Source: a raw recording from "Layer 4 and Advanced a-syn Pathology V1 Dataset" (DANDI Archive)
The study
Alpha-synuclein preformed fibrils, which seed Lewy-like aggregates, were injected into mouse primary visual cortex (V1), and neuronal calcium was imaged there in vivo: layer 4 at 3-6 months after injection, and another mouse line at a later stage.

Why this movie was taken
It is one of many recordings collected to follow neuronal activity, not chosen for its content. Live Scnn1a-Cre:GCaMP8s mouse 1999, 5 months after injection; the file does not say whether it received fibrils or was a control. Two-photon imaging of GCaMP8s, mainly in layer 4 excitatory neurons; it brightens when they fire and does not label aggregates. The run is labelled DG, read as drifting gratings; stimulus times are not stored. Left: fluorescence, fixed contrast. Right: same field, dF/F above each pixel's 30th percentile in this clip, black 0% to white +87%; fine speckle is noise and embossed edges are tissue motion. Recorded at 10 Hz, 4 frames averaged, so 0.4 s per frame; 150 frames, 0 to 59.6 s of clip time, an excerpt (raw frames 562-1161 of 1500). Frames were rigidly aligned (largest shift 5 px), shrunk and smoothed; bleaching is uncorrected. Spatial scale unknown; the view may be rotated or mirrored.

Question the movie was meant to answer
Which cells in this field change in calcium signal during the visual stimulation run, when, and are any changes shared between cells?

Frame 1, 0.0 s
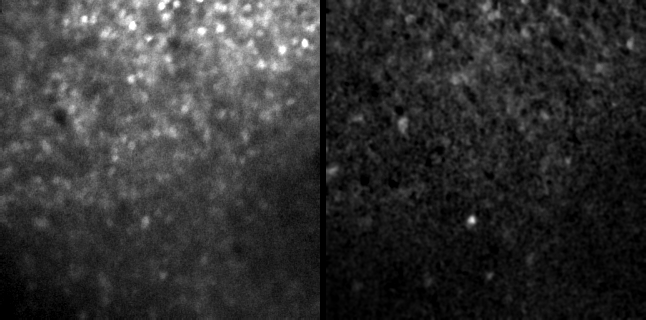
Layer 4 excitatory neurons in mouse V1 receive the thalamic relay of retinal input, sharpen it through recurrent and inhibitory circuits, and pass it mainly to layer 2/3. When one fires, voltage-gated channels admit calcium, which GCaMP8s binds and reports. The indicator rises within tens of milliseconds and decays over hundreds, so each 0.4 s frame blends several spikes. If gratings are being shown, neurons tuned to the current orientation and direction should respond together while others stay quiet. In the wider study, fibril-seeded alpha-synuclein might disturb that balance, but this animal's treatment is unknown and aggregates are unlabelled.

At this moment activity is sparse. One compact, soma-sized source in the dimmer tissue is well above its own baseline, matching a faint cell in the fluorescence view, and a second, weaker one is raised in the denser cell region, with a few fainter patches elsewhere. Most of the densely packed, brightly fluorescent somata are near baseline, so their brightness probably reflects indicator level, resting calcium or optical access rather than current firing. Likewise, the dim territory may be less well labelled or shadowed, and is not necessarily silent. The active cells are scattered, with no field-wide event, though one frame cannot show whether they share a drive.

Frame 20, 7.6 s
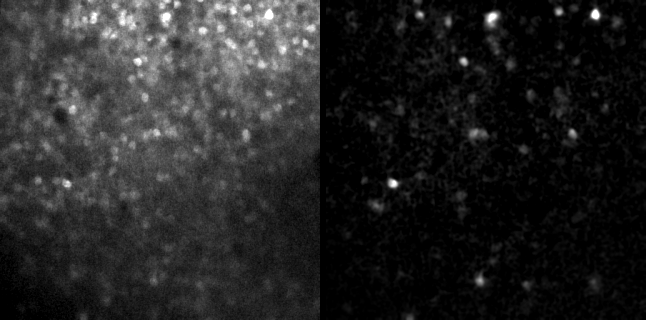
Layer 4 passes through two waves of firing, separated by a near-silence, with cells joining and dropping out at different times. One soma in the dense region brightened strongly by 1.2 s, as the first active cell faded. By 2.4 to 4.0 s, about two dozen scattered cells were raised together, including several beside the dark, probably vascular gap. The whole field then dropped at 5.2 to 6.0 s, and most cells fell with it. Within one frame, at 6.4 s, two cells in the densest region jumped to the display ceiling, where they remain, while the sparser-tissue cells of the first wave mostly stayed down. Only a few neurons, such as one at the edge of the dense region active since about 1.6 s, took part in both. GCaMP8s decays too fast for a single burst to explain that, so they probably fired again or kept firing.

Two cells in the intermediate tissue, a few soma widths apart, were active in succession: one peaked at 4.4 to 5.2 s and faded, and the other is bright now. Partly overlapping onsets fit shared visual drive filtered by each cell's tuning, but running or arousal could also recruit cells, and no stimulus times separate these. The diffuse background was high from 2.0 to 4.8 s and low at 5.2 to 6.0 s with image sharpness unchanged, so neuropil activity is a more likely source than a focus shift.

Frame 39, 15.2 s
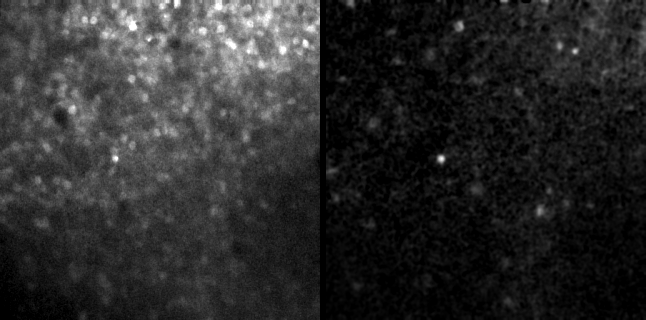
The layer 4 episode has ended, leaving one neuron elevated largely independently of its neighbours. The two cells in the densest region were still well up at 8.8 s and fell at 9.2 s as the whole field dropped, and by 10.0 s almost every soma was near baseline. A neuron at the far edge of the dense region led the next rise at 10.4 s but faded by 12.0 s. A compact cell in the middle of the field, barely raised at 10.0 s, overtook it by 10.8 s, reached the display ceiling at 11.2 s, and has held at roughly two thirds of that level or more since. Staying up for over 4 s suggests repeated firing, with calcium entry outpacing extrusion, though slow calcium clearance in this cell could contribute. Its signal persisted at 14.0 s when almost all others were quiet, so a population-wide drive such as arousal does not readily explain it; narrow tuning or private input might.

A different few dense-region cells, including two neighbours, are raised now. The diffuse background has fallen three times, near 5.6, 9.2 to 10.0 and 13.2 to 14.0 s, about 4 s apart. The field stayed sharp through each fall, which favours paced input reaching the neuropil over focus shifts.

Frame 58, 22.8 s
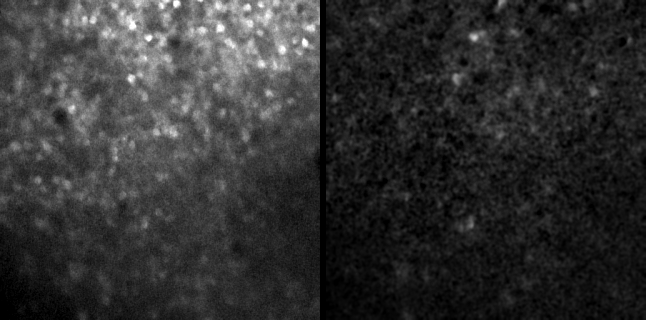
Layer 4 passes from one persistent neuron to new groups that come and go with a field-wide rhythm. The mid-field cell stayed strong through 16.4 s, then fell almost to baseline by 17.6 s. That quick fall makes slow calcium clearance a less likely reason for its long signal and favours repeated firing that stopped.

At 17.6 s a single dense-region soma stood out. By 19.2 s about ten scattered cells were raised, two strongly in the sparser tissue. A different dense-region neuron reached the display ceiling at 20.0 to 20.8 s, as a cell beside the dark gap also rose; it fell to about a third of the display range by 22.4 s and is now rising again with two dense-region neighbours. This changing membership fits recruitment of differently tuned cells.

The diffuse signal was low at 17.2 to 18.4 s and at 21.2 to 22.4 s, and has now returned. With the earlier lows near 5.6, 9.6 and 13.6 s, this makes five falls spaced about 4 s apart. Apart from slight blurring at 17.6 s, sharpness did not change, so focus and movement do not explain the rhythm. In layer 2/3 of mouse V1, neuropil follows moving gratings more reliably than single cells do (PMC5519560), so a stimulus repeating about every 4 s is a plausible pacemaker here.

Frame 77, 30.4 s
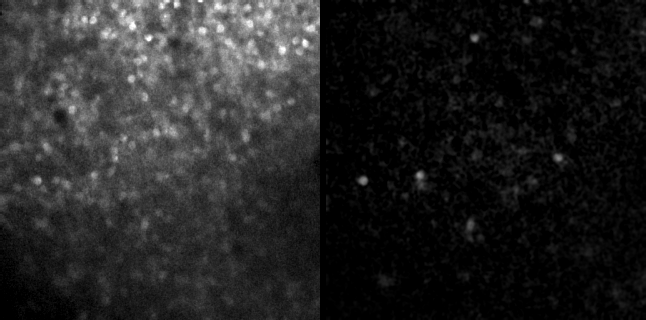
Layer 4 keeps rotating which neurons fire, while one dense-region neuron returns turn after turn. At 23.2 to 24.0 s one cell in the sparse tissue was strongest, then largely faded by 25.2 s. At 24.8 s a neuron near the dark gap and the dense-region neuron that dominated at 20.4 s rose together with several weaker cells. The gap cell was bright again at 26.4 s and weaker by 28.0 s. The dense-region neuron waxed and waned, peaked again at 28.4 s, and stayed up through 29.2 s, joined then by a close neighbour. It has therefore been active for most of about 11 s, and is now declining as most of that group falls quiet. Its repeated rises favour separate bouts of firing over one slow calcium transient.

Two cells in the intermediate tissue were raised earlier, one at 24.0 s and the other at 24.8 to 26.4 s. Both were bright at 29.2 s and remain up with a third cell. Such returns could reflect a repeated preferred stimulus, or recurrent input and changes in state.

At 25.2 s several somata were bright while the diffuse signal was low, so their activity does not depend on that background. The low points at 25.2 to 26.0 and near 30.0 s keep the spacing of about 4 s. The diffuse rise at 28.0 to 28.8 s came with dark-edged cells and some blurring, so motion probably contributed there.

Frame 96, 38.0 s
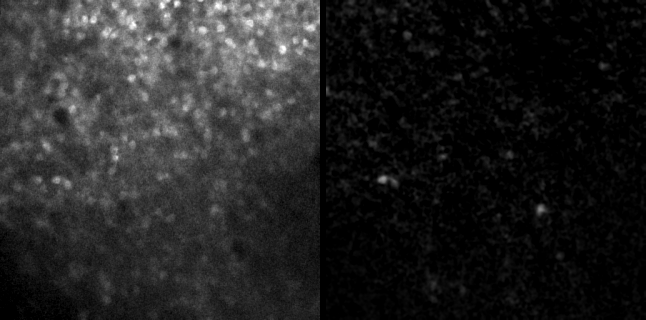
Layer 4 recruits another brief, broad group, which then narrows to a few sustained cells. Of the three intermediate-tissue cells up at 30.4 s, two fell near baseline by 31.6 s and the third weakened, while a cell in the dimmer tissue was strong from 30.8 to 32.0 s. That cell also led at 19.2 s and was the first one active at 0.0 s, so it returns to the same input or state. At 32.8 s about eight scattered somata were raised together, some new and two close together in the sparse tissue. Most had faded by 34.4 s, as expected of GCaMP8s after a short burst.

One member stayed up from 32.4 s to now, with small dips, probably by repeated firing, and is weakening. Its neighbour, active at 30.4 s, returned at 36.4 to 36.8 s and has dropped out; another close cell on the other side is now weakly up. A sparse-tissue neuron, rising by 34.4 s, also persists. Shared tuning or local excitation could link these neighbours.

The diffuse rise at 32.4 to 32.8 s lacked obvious edge shading, making neuropil activity plausible there. At 32.4 s fluorescence in the dark gap rose by the same fraction as in the tissue around it, probably because light from active neuropil is blurred into it. The sustained cell stayed bright at 35.6 s, when background was low.

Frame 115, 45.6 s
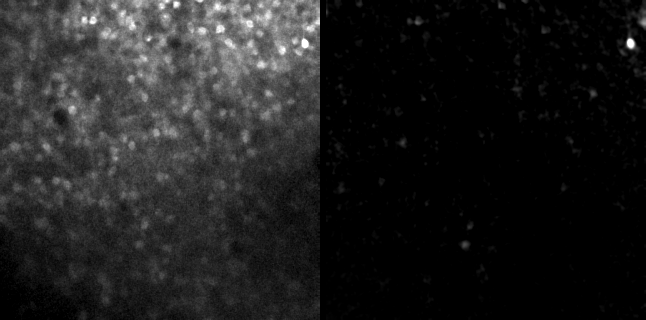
Layer 4 falls into sparse, cell-specific firing, and one neuron at the far edge of the dense region becomes by far the strongest source. The sustained intermediate-tissue cell weakened unevenly, low at 38.8 and 40.4 s with weak returns between and after, through 44.4 s. The persistent sparse-tissue neuron was still visible at 40.4 s and gone by 41.6 s. Another sparse-tissue cell peaked weakly at 41.6 s, and a dense-region cell fired from 40.8 to 42.4 s.

The far-edge neuron, which also fired near 10.4 s, was at baseline at 40.4 s and faintly raised by 41.6 s. It then jumped at 42.4 s, sagged by 43.2 s, and climbed again to the display ceiling by 45.2 s, where it remains. Two steps with a sag between suggest at least two bouts of firing, the second stronger or more sustained, perhaps to a preferred grating. Two neighbours rose with the first step; one faded by 43.2 s and the other by 44.4 s, so they do not share all its drive.

The brief field-wide rise at 44.4 s left this neuron bright when it ended. Synchronous neuropil input is possible, but a bright-dark pair of cells points to some motion.

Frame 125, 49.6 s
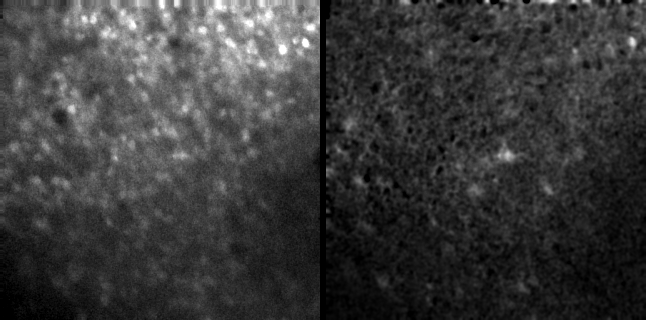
One layer 4 neuron holds its calcium high while a different group near the dark gap fires in two short turns. The far-edge dense-region neuron stays near the display ceiling through 48.4 s, then shrinks at 48.8 to 49.2 s, while the field is still sharp. About 4 s near the ceiling, and longer above baseline, is well beyond GCaMP8s decay and supports continued firing that is now easing, though its lower signal at 49.6 s may be partly focus loss.

The cell beside the gap and several scattered neighbours rose by 46.8 s, were quiet at 47.2 to 47.6 s, and the gap cell returned by 48.4 s with a partly different set. Recurring input to overlapping ensembles could explain this. The far-edge neuron stayed up through the lull, so it does not follow that drive.

A mid-field site of closely spaced cells, faint at 48.0 to 48.8 s and back to baseline at 49.2 s, is bright at 49.6 s, alongside two other cells nearby. The broad rise at 49.6 s comes with smeared, dark-edged somata, so brain movement probably contributes strongly, and this frame alone cannot show whether all three fired.

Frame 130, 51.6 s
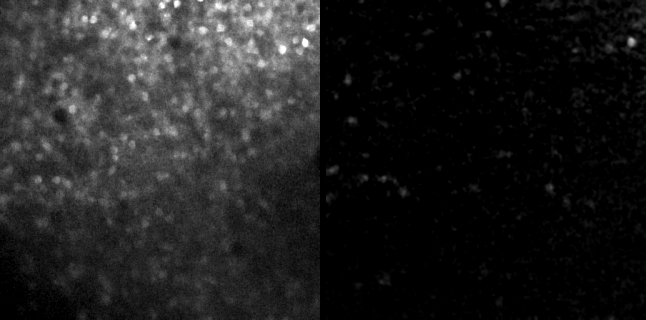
Layer 4 activity passes from a mid-field group to cells on the gap side, then subsides, while the far-edge neuron outlasts both. The mid-field neuron and its two companions stay up at 50.0 s as the diffuse rise recedes and the field sharpens, so all three were probably firing. The first fades by 50.4 s and flickers back at 50.8 s, and one companion remains raised through 51.2 s, so they probably share some input without firing identically.

Three somata in the intermediate tissue on the gap side brighten together at 50.8 s. Two of them are the neighbours that fired between 29 and 38 s, largely in turn; this time they rise and fall together, so they can share drive without always doing so. Two cells nearer the gap are weakly up too. Near-simultaneous onset suggests common input, perhaps with local excitation, although the accompanying diffuse rise has some edge shading. The three have already weakened by 51.2 s, like a brief burst.

The far-edge neuron brightens again at 50.8 to 51.2 s, so its firing had eased rather than ended. At 51.6 s it is weaker yet still strongest, as the diffuse signal falls in a sharp field, which more likely reflects less neuropil input than a focus shift.

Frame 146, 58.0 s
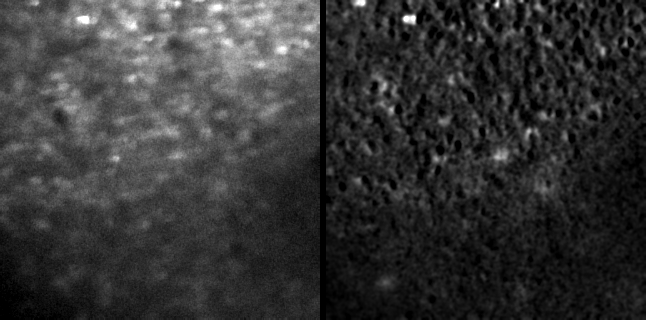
Layer 4 thins to a few active cells, then recruits a sparse-tissue neuron and a dense-region one before brain movement obscures most firing. At 52.8 s a neuron in the intermediate tissue and several sparse-tissue cells are up with a diffuse rise. By 53.6 s the diffuse rise and most of these cells have faded, but that neuron remains. It is gone by 54.8 s, when one sparse-tissue cell, up since 54.0 s, stands out in a sharp, nearly silent field, with a second sparse-tissue cell just detectable.

That second cell becomes very bright by 56.0 s and is still up at 56.8 s, after the first has faded. It is the same neuron that was strong at 19.2 and 30.8 s, so it fires in recurring bouts. Overlapping but unequal responses fit partly shared input filtered by each cell's tuning. The far-edge neuron, weak by 52.8 s, brightens again at 55.6 to 56.4 s, so it too probably fires in separate bouts.

Blurring begins by 56.8 s, and at 58.0 s stretched, dark-edged somata mark strong movement, so the widespread rise is not reliable evidence of synchrony. A very bright dense-region source is likely a real burst, because it was already raised as one compact soma at 57.6 s; its doubled outline at 58.0 s is probably one cell caught in two positions. The sparse-tissue neuron was already falling by 57.2 s, so its bout was probably ending.

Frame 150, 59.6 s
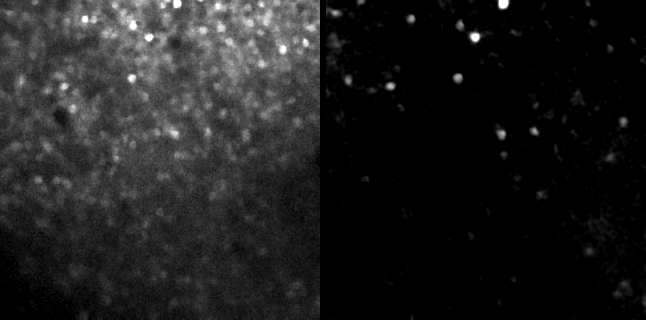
Layer 4 switches on abruptly as the movement briefly pauses, in one of the largest shared episodes of the clip, and it ends with a dozen or so cells still active. In the fairly sharp frame at 58.4 s about thirty cells are raised at once. In mouse V1, running increases the visual responses of excitatory neurons in layers 2/3 and 4 (PMC5030095), so a change of state may have boosted this group, but neither running nor stimulus was recorded here. Movement returns at 58.8 to 59.2 s, so the exact number is uncertain.

The very bright dense-region source is a compact soma at 58.4 s and decays through 59.6 s, as expected of a genuine burst. A neuron near the dark gap is at the display ceiling at 58.4 to 58.8 s and fades after 59.2 s. A mid-field cell falls by 58.8 s as a nearby cell rises. Two dense-region neurons, one at the field border, stay near the display ceiling, from 58.4 and 58.8 s respectively, to the end, suggesting repeated firing. A third keeps its calcium raised as the diffuse signal collapses in a sharp field at 59.6 s, so it is not following the background. These three also rose together at 22.8 to 23.2 s.

Across the clip, firing comes in loosely shared, overlapping groups plus prolonged bouts in single neurons, over a field-wide signal that repeats about every 4 s. That rhythm fits regularly repeated gratings, but without stimulus times neither tuning nor a role for state can be established, and nothing here indicates pathology.

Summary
Layer 4 excitatory neurons relay thalamic visual input through recurrent and inhibitory circuits. Their spikes admit calcium, which GCaMP8s reports over hundreds of milliseconds, so signals lasting seconds usually imply repeated firing.

Firing was sparse at 0.0 s, about two dozen scattered cells were active at 2.4 to 4.0 s, and after a field-wide drop at 5.2 to 6.0 s a second, mainly dense-region wave began at 6.4 s. Most cells were quiet by 10.0 s, then one mid-field neuron stayed up from 10.8 to 16.4 s. One dense-region neuron was active through most of 19.6 to 30.8 s and again from 58.4 s. Mixed groups followed at 19.2, 24.8, 29.2 and 32.8 s, each dissolving unevenly. A far-edge dense-region neuron fired near 10.4 s, rose in two steps from 42.4 s, stayed near the display ceiling to 48.4 s, and brightened again at 50.8 and 56.0 s. One sparse-tissue neuron was up at 0.0 s and returned strongly at 19.2, 30.8 and 55.6 s. About thirty cells rose at 58.4 s, just after strong movement, and a dozen or so remained active in a sharp field at 59.6 s. The diffuse field signal rose and fell about every 4 s, with movement adding to it at 28.0, 49.6 and 58.0 s.

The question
The movie answers this partly. It shows which individual layer 4 neurons change, and when: the mid-field cell at 10.8 to 16.4 s, the dense-region cell at 19.6 to 30.8 s, the intermediate-tissue cell at 32.4 to 38.0 s, the far-edge neuron from 42.4 s, and two dense-region cells from 58.4 and 58.8 s to the end. Changes are shared in two ways. Groups of somata rise together, loosely, at 2.4 to 4.0, 6.4, 19.2, 24.8, 32.8 and 58.4 s, with different durations. The whole field also shares a modulation of about 10% that repeats every 4 s, falling most steeply around 1.2 s into each 4 s block of the clip. Four other grating runs, two from this mouse and two from other mice, have a 4 s component at a similar phase relative to the start of recording, weakest in one of them; the one spontaneous run examined does not. The modulation scales with local fluorescence, so it is not stray screen light, and sharpness barely follows it. It therefore most likely reflects stimulus-paced neuropil activity, though which part of the cycle is grating cannot be told. Single somata follow the cycle only weakly once this shared signal is removed. No change can be assigned to a particular grating, sharing during the movement at 49.6 and 58.0 s is unreliable, and nothing here reveals the animal's treatment.

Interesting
1. The field-wide signal keeps a 4 s beat while individual cells mostly do not. Neuropil in layer 2/3 of mouse V1 follows gratings more reliably than single cells do (PMC5519560), and layer 4 may behave alike, with each tuned cell answering only some cycles. Confidence is good for the rhythm, moderate for its cause. Test by aligning full runs to logged stimulus times, and with blank-screen runs in the same field.

2. Three dense-region neurons, one at the field border, rise together at 22.8 to 23.2 s and again at the end. Even before the final episode their signals are correlated (mean r about 0.36, against about 0.04 for pairs of active cells). They could form a recurring ensemble with shared tuning or input. Confidence is moderate, because they were picked out after the event and movement preceded the last episode. Test with neuropil-subtracted traces across the full run and with stimulus times.

3. Single neurons hold calcium high for about 4 to 6 s, and one is active through most of 11 s in repeated bouts, while neighbours fall quiet. This could reflect narrow tuning, strong private input or altered excitability. I am fairly sure of the persistence, but not its cause. Spike inference on unaveraged frames, targeted electrophysiology and comparison with known fibril-injected and control mice would help.

